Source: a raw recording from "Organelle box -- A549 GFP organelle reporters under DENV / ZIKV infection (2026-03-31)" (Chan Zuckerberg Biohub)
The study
Live A549 human lung adenocarcinoma cells, each well carrying one GFP-tagged organelle marker, were imaged in 3D every 6 h on a spinning-disk confocal, either uninfected (two wells) or infected with dengue or Zika virus.

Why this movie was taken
It is one of 9 dengue fields (well C3) filmed with the EEA1 marker; 9 Zika fields (D3) and 17 uninfected fields (A3, B3) are the comparison. Nobody chose it for what it shows. Left panel: GFP-tagged EEA1, an early endosome marker, as the archive's maximum projection, which may not span the full cell depth; gamma 0.7, fixed contrast, brightest parts can saturate. Right panel: label-free phase of the same field, one plane, reconstructed from brightfield. Scale 0.352 µm per pixel. Only 4 frames, at 0, 6, 12 and 18 h after the first; filming began a few hours after virus was added, exact delay and dose not given. No channel reports which cells are infected. Cells can move, divide or detach unseen between frames. No correction for bleaching, drift or focus. Fields of one well may overlap and are not independent replicates.

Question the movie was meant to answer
Do the early endosome marker's distribution and brightness, or the cells' shape and number, change over 18 h in a dengue-infected well, and does this differ from uninfected or Zika wells?

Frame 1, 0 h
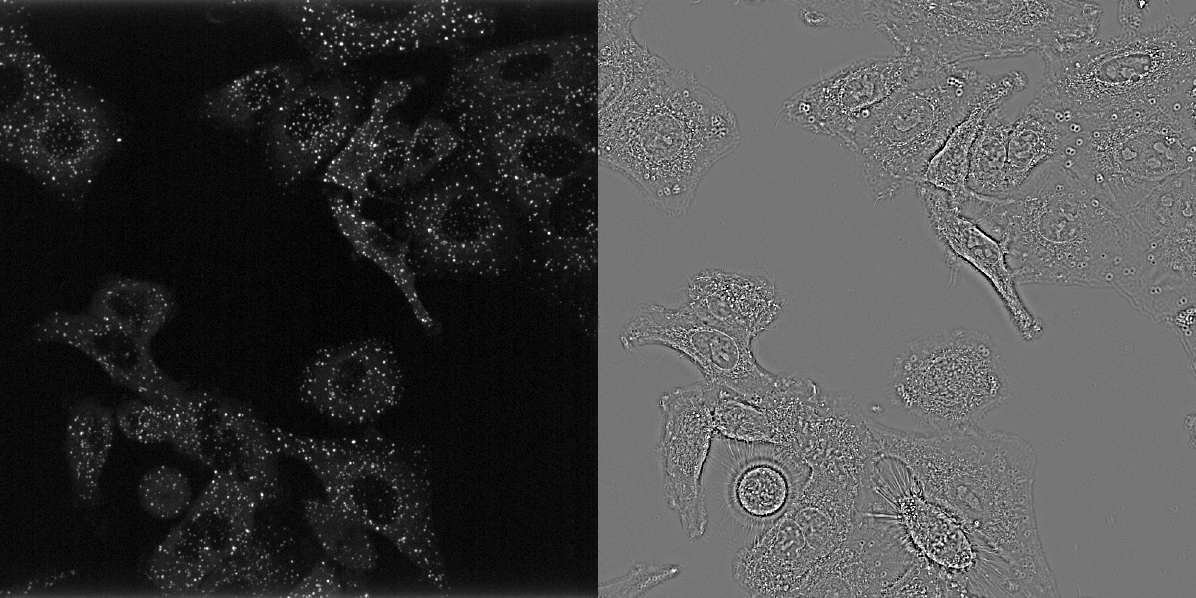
These A549 lung epithelial cells are sorting endocytosed cargo through many separate early endosomes. From other work, EEA1 cycles between cytosol and membrane: Rab5 and the lipid PI3P recruit it to early endosomes (PMC12162657), where it tethers incoming vesicles for fusion before cargo is recycled or sent toward lysosomes. Dengue virus enters by endocytosis and crosses this compartment quickly: in another cell line, tracked particles fused mostly in late endosomes, on average 12.5 minutes after infection (PMC2592694). It then replicates on ER membranes. Because filming began hours after virus was added, the first wave of entry is probably largely over, so the movie mainly tests whether later infection disturbs endosomes or cell health.

At this point the network looks ordinary. EEA1 marks discrete puncta scattered through the cytoplasm of most cells, above a faint haze that is probably unbound cytosolic protein. Nuclei are mostly dark; the puncta over some probably lie above or below them, merged by the projection. Cells differ in brightness, which could reflect expression or thickness.

Most cells are spread in two main patches with open substrate between; one cell sits alone above the lower patch, and two at the edge of the upper patch are spindle-shaped. One cell in the lower patch is spherical with radiating retraction fibres, and another about 65 µm away is partly rounded with similar fibres. In both, EEA1 is more diffuse and its bright puncta are fewer. The spherical cell is not dimmer overall, because its haze is stronger, as expected if it is thicker; the partly rounded one is dimmer. Mitosis or respreading after it is plausible, but detachment is possible. Nothing here identifies infected cells.

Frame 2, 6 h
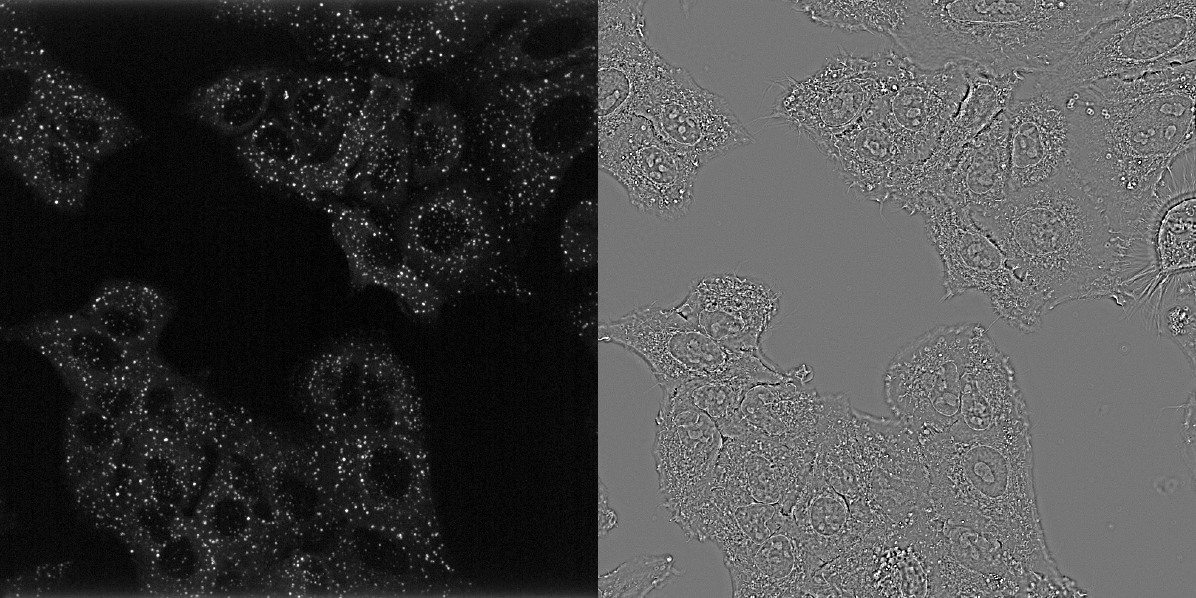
The cells are still spreading, closing gaps and probably dividing, with no death visible; they cover about 66% of the field, up from 59%. That does not argue against infection: in another study A549 cultures infected with dengue looked no different from mock at 28 h (PMC3966871). In the lower patch the spherical cell and the partly rounded one are gone, and flat, nucleated cells fill both places without obvious debris. That favours mitosis or respreading over the detachment I allowed for earlier, although 6 h steps hide the event itself. The formerly isolated cell's position now holds two close nuclei at the edge of the joined patch, suggesting recent daughters or a binucleate cell. In the small group at the upper-left edge of the field, two smaller nuclei with a border between them have replaced one large nucleus, a probable division. The spindle-shaped cells have become broader.

At the right edge, where cells lay flat before, a cell is now rounded with retraction fibres. Its EEA1 is diffuse with few bright puncta, as in the rounded cells at 0 h, so this pattern goes with rounding, plausibly as cells enter division. One cell at the lower margin has gathered coarse granules beside its nucleus, whose cause is unknown.

Elsewhere EEA1 remains on small, scattered puncta of unchanged size and density, about 65 per 1,000 µm², so endosomal recruitment persists. Infection may be absent, early or without effect on this compartment.

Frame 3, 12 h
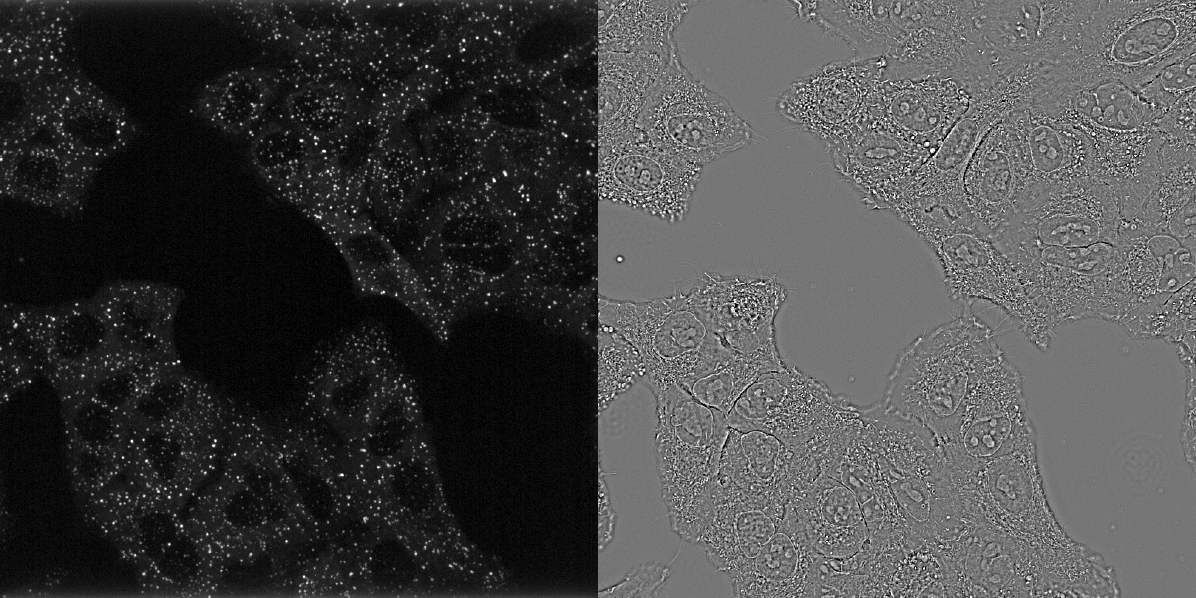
The cells are still growing and closing the layer, now over about 71% of the field, and no cell death is visible. Flat cells have replaced the rounded cell at the right edge. Two nuclear outlines abut there with no visible cell border between them, so this could be a pair of daughters, a binucleate cell or one lobed nucleus. As with the earlier rounded cells, respreading fits better than death, though the event itself went unseen. In the upper patch, a broad cell that had one large nucleus now has two nuclei in its place, with a thin row of EEA1 puncta and a sharp phase-dark line between them. The line looks like a cell border, so these are probably daughters, although a neighbour could have moved in. Their endosomes may simply be confined to the thin strip of cytoplasm between the two nuclei. The paired nuclei at the top of the lower patch have moved apart, favouring two cells over the binucleate alternative. The patches now almost touch, with fine fibres spanning the gap, and a cell at the upper margin has stretched along it.

Some free borders have become beaded with small round blebs: the lower edge of the upper-left group, and a cell that has come in from the left edge to meet the lower patch. At the top left of that patch, a cell has coarse granules gathered in it. Both states could reflect division, active edges or stress, and neither identifies infection.

EEA1 still marks many separate puncta. Their typical size and brightness match those at 6 h, so there is no sign of endosome swelling or loss of EEA1 recruitment.

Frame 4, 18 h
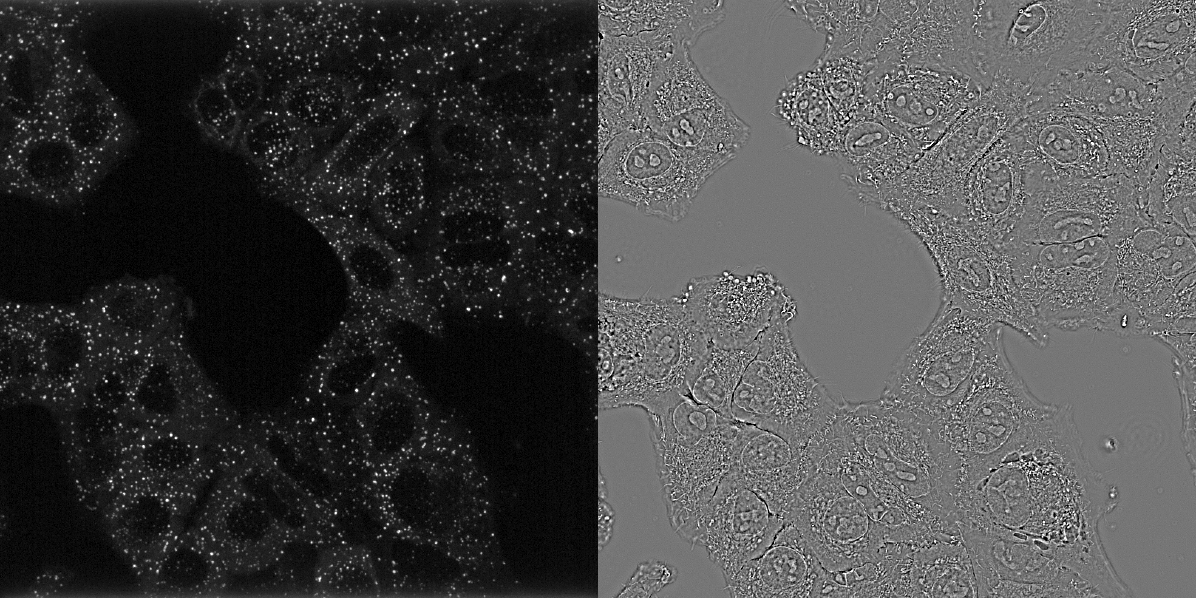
The cells have joined their two patches and cover about 75% of the field: the broad cell topping the lower patch has narrowed into a bridge that meets the margin cell above, leaving a smooth concave edge on the open side. This suggests cell-cell contact with tension along the free border. At the upper patch's left tip, two small, close nuclei now occupy a compact region where one was clear before, so a division is likely. This compact region is also beaded with blebs.

The cell at the top left of the lower patch, already granular at 12 h, now has a border beaded with small blebs; its EEA1 puncta are about as dense as in neighbouring cells. Meanwhile the beaded edge seen at 12 h in the upper-left group has become smooth, so blebbing can pass without loss of the cell. At the lower right, a cell that looked ordinary at 12 h now has coarse granules around a broad EEA1-poor area that includes its nucleus, with puncta about twice as dense along its inner side. Rounding before or respreading after division could explain these cells, as could early stress or infection; without later frames or an infection marker, this stays open.

Elsewhere EEA1 still marks separate puncta, so early endosomes persist without field-wide collapse or swelling. Any dengue effect needs comparison with the uninfected and Zika wells.

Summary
EEA1 is recruited from cytosol to early endosomes by Rab5 and PI3P, where it tethers incoming vesicles for fusion. Throughout the movie these A549 cells kept EEA1 on many separate puncta over a faint haze that is probably cytosolic, so endosomal recruitment persisted while the cells spread and probably divided. At 0 h, two patches were separated by open substrate, and one spherical and one partly rounded cell had more diffuse EEA1 with few bright puncta. By 6 h, flat, nucleated cells occupied both places, while another cell at the right edge had rounded, also with diffuse EEA1. By 12 h, flat cells had replaced that one too, and two nuclei with a border between them lay where a broad upper-patch cell had held one. By 18 h, the patches had joined through a narrow cell bridge, and two small nuclei had appeared at the upper patch's left tip. Division fits these replacements best, but no division was caught. Several cells became beaded with blebs or coarsely granular from 6 h on, without visible death; their cause is unknown.

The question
This movie answers the question partly. EEA1 puncta stayed at about 65–71 per 1,000 µm² of cell area, with unchanged typical size and brightness; mean EEA1 signal rose by roughly a tenth, which thickness, projection depth or focus could explain. Rounded and spindle-shaped cells gave way to broader, flatter ones by 6–12 h. Cover rose from 59% to 75%, and visible nuclei from roughly 25 to 35 by eye, with an unknown share from migration.

Against three uninfected fields, one Zika field and one more field of this dengue well, I found no clear dengue-specific change in EEA1. The dengue fields had slightly dimmer puncta, but already at 0 h, so this may be a difference between wells. Puncta density over time was 60–71 in dengue, 69–74 in uninfected and 78–81 in the more crowded Zika field, with no loss over 18 h in any condition. Cover rose by 12 and 16 percentage points in the two dengue fields and 21–30 in the uninfected ones; this hints at slower expansion, but one dengue well cannot establish it. The Zika field started nearly full, so its growth is not comparable. Absence of visible damage does not show absence of infection: A549 cultures infected with dengue in another study looked like mock at 28 h (PMC3966871). Infected cells are unmarked, so nothing here can be assigned to the virus.

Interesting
1. A row of EEA1 puncta lies beside a phase-dark border between two facing nuclei in the upper patch at 12 h, and more weakly at 18 h. Endosomes may gather near a new daughter-cell border: Rab5 has been found in the cytokinetic bridge (PMC6679584). Or the puncta are merely squeezed into thin cytoplasm between nuclei. I am confident of the row, less so of its cause. Imaging every few minutes with membrane and midbody markers would test this.

2. Rounded cells at 0 and 6 h have diffuse EEA1 and few bright puncta. A metaphase-like cell in the Zika field looks similar, but rounded cells in an uninfected field vary and one keeps many bright puncta. This could mean weaker recruitment in mitosis, or crowding and incomplete depth in a thick cell. Confidence is low. Full-depth stacks with a DNA marker and a PI3P probe would separate these.

3. Blebbed and granular cells could be dividing, stressed or infected. Similar cells occur in the uninfected fields, so the appearance is not specific to dengue. A beaded edge at 12 h was smooth at 18 h, and granules in a cell at the lower margin at 6 h were fewer at 12 h, which suggests some of these states are transient. Confidence is moderate. Longer filming, then staining for dengue NS3 or double-stranded RNA, cleaved caspase-3 and phospho-histone H3, would distinguish them.

